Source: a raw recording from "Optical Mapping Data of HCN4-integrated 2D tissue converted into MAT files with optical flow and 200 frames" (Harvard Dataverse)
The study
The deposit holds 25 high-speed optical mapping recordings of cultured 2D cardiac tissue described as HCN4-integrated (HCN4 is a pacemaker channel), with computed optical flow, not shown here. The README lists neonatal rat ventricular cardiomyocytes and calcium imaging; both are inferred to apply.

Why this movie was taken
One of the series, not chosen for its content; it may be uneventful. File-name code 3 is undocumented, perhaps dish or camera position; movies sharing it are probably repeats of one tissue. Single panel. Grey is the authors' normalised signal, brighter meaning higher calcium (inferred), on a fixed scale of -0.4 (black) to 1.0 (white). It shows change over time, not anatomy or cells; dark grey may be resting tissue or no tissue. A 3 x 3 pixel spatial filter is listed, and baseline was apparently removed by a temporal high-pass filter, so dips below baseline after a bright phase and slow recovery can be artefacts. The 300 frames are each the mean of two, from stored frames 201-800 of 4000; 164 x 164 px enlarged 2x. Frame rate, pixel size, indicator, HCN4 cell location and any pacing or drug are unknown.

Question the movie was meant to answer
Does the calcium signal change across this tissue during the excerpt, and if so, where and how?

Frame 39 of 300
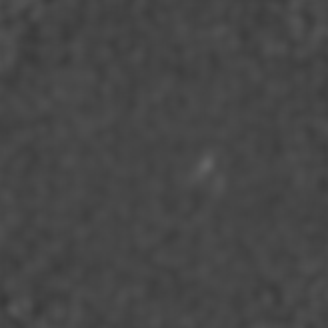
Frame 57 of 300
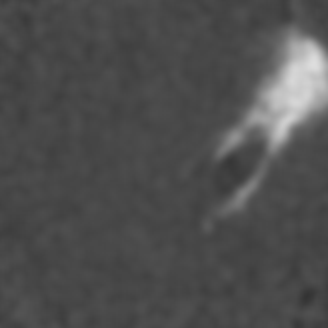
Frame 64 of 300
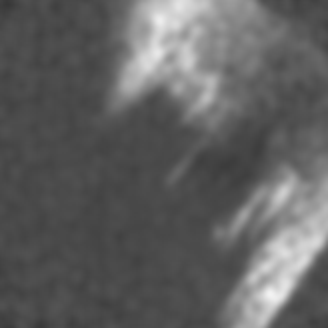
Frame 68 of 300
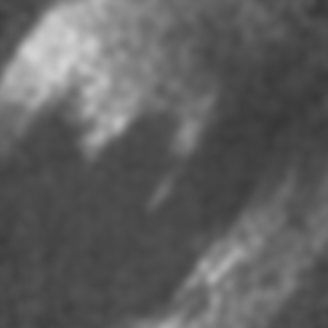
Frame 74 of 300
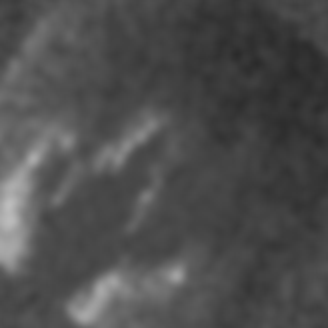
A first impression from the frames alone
The trail drops out at the same phase and place in every cycle, then jumps a short step. Seen: the spot near-vanishes at about 13, 101, 189 and 278, almost exactly 88 frames apart, and each time reappears a short step away (18, 103, 197, 282). Frame 188 shows essentially nothing between clear spots at 180 and 197. Random noise would not keep this phase. Inference: this may be a fixed delay where the impulse crosses a few undetected cells or a passive bridge such as fibroblasts, or the point where a separate focus takes over. It is the one step on which re-entry versus focus depends.

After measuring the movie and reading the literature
A fading trail, not a true missing step
The faint moving spot dims at about the same moment in each cycle of this heart-cell sheet, but one dim patch seems to fade as the next brightens, and in three other recordings of what appears to be the same sheet this small area is where beats begin.

Whether the first spot triggers the second cannot be tested here: the cycle hardly varies (D intervals 87, 88, 89 frames) and the first spot's timing is too noisy. What follows is about what is seen.

Each cycle ends with the calcium wave closing in on the lower left and a dim spot lingering just below the centre (B). It gives way to another about 14 native pixels up and right (D), and a faint trail creeps on until a full wave breaks out. This happens in 4 of 4 cycles. A gap at the hand-over is visible in 3 of 4; in the fourth, B is still lit at frames 278-279 and D follows at 280. Similar weak frames occur elsewhere.

The four-cycle average shows B fading while D rises, each at about a third of full strength at the dimmest moment, with no unexplained light between them. Single cycles, fitted separately, agree but only at about two to three times noise. The hand-over may be smooth or a hop between two cell groups; the blur does not allow a choice. It is not specially delayed: 1.2-1.6 pixels per frame in single cycles, no slower than the later trail. My earlier finding from averaged traces that it was the fastest part did not survive this check.

The sibling recordings help most. After a consistent offset of about 2 pixels, they show the same patch silent before the beat and first to light in 11 of 11 testable beats: at D in rec1224, near B in rec1220, varying between them in rec1216. The midpoint gives ordinary transients in all three, which argues against a passive fibroblast bridge. D to H takes 5-7 frames there and 24-25 here.

My reading, an inference, is that here the patch is the slow limb of a re-entrant loop. Activity almost never stops (longest silence 5 frames, against 34-48 in the siblings). Against it, the return into B is not cleanly traced: nearby points rise about ten frames earlier, weakly. A pacemaker at D with a matched rate remains possible.

The excerpt is 600 of 4,000 stored frames, so the switch between behaviours is not seen; frame pairing and spatial filtering could hide a very short gap. The record reports none of this. Re-entry within a pacemaker region is known in the human sinoatrial node, and re-entry with a locally slow stretch in neonatal rat monolayers. The dropout is modest; the patch's double role, in one apparent tissue, is the better lead.

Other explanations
1) Separate pacemaker at D, B being a dying remnant (about 0.3): for, rec1224 beats start at D in 4 of 4 with nothing before, no light beyond the spots' blur lies between B and D, and the return into B is not traced. Against, D follows the B fade in 4 of 4 cycles. Not excluded.
2) Passive or undetectable bridge (about 0.07): against, midpoint transients in 3 of 3 siblings, robust to 3 px offsets. Caveat: blur from neighbours contributes, and the midpoint is slightly weaker than D (0.116-0.136 vs 0.15-0.18).
3) Fixed extra delay at the step: not supported; B-D is not slower than the later trail.
4) Noise only (<0.05) for the spots; noise does decide which frames look empty.
5) Filter: B sits beside the dark undershoot of the outer wave, which raises its local contrast; raw smoothed traces keep the B-D order.
6) Splice or saturation: no repeated frames, saturated fraction 1e-6.
7) Averaging: the authors' 3 x 3 filter and the pairing of frames broaden spots and can hide a gap of one stored frame; the four-cycle mean smears about 1 frame of jitter, checked per cycle.

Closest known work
Nearest: PMC6981137 (passages read), optical mapping of explanted human sinoatrial node under sodium-channel block; intranodal conduction slows, unidirectional block arises, and micro- or macro-re-entry runs within the pacemaker structure. Same idea, a pacemaker region becoming the slow limb; differs in organ, signal and drug.
PMC4452796 (passages read): neonatal rat monolayers, calcium mapping; re-entry with a locally slow stretch, mostly focal activity otherwise. Same kind of preparation; the passages read do not show one patch in both roles.
PMC6004038 (passages read): HL1-6 re-entry cores are lines and groups of blocked cells, most silent; block rather than a faint trail.
PMC5119821 (passages read): simulation in which a wave creeps through a microfibrotic patch and emerges as a localised ectopic pacemaker.
PMC5644204 (passages returned): progenitor-cell co-culture with regional slowing and accelerated automaticity.
PMC7411206: search result only, not opened.
Left as new: only that one patch appears in both roles in one cultured sheet, from 4 recordings.

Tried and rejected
'Fastest step' (from mean traces): withdrawn after per-cycle timing. Bridging light at the midpoint (1 of 588 null boxes): explained by blur of the two spots. Cross-correlation jitter for re-entry versus focus: B +3.6, -2.7, -3.3, +2.4 and D +0.5, -0.6, -0.4, +0.5 share signs, but n = 4 and B is noisy, so undecided. Breakout by threshold gave a double crossing (219, 223). A check crashed before rec1216; a check completed it. Cycle 4's H time (299.6) is cut off by the end of the excerpt and not used. Sibling cycles of about 70, 76 and 80 frames lack the trail, so cannot test a fixed B-D delay.

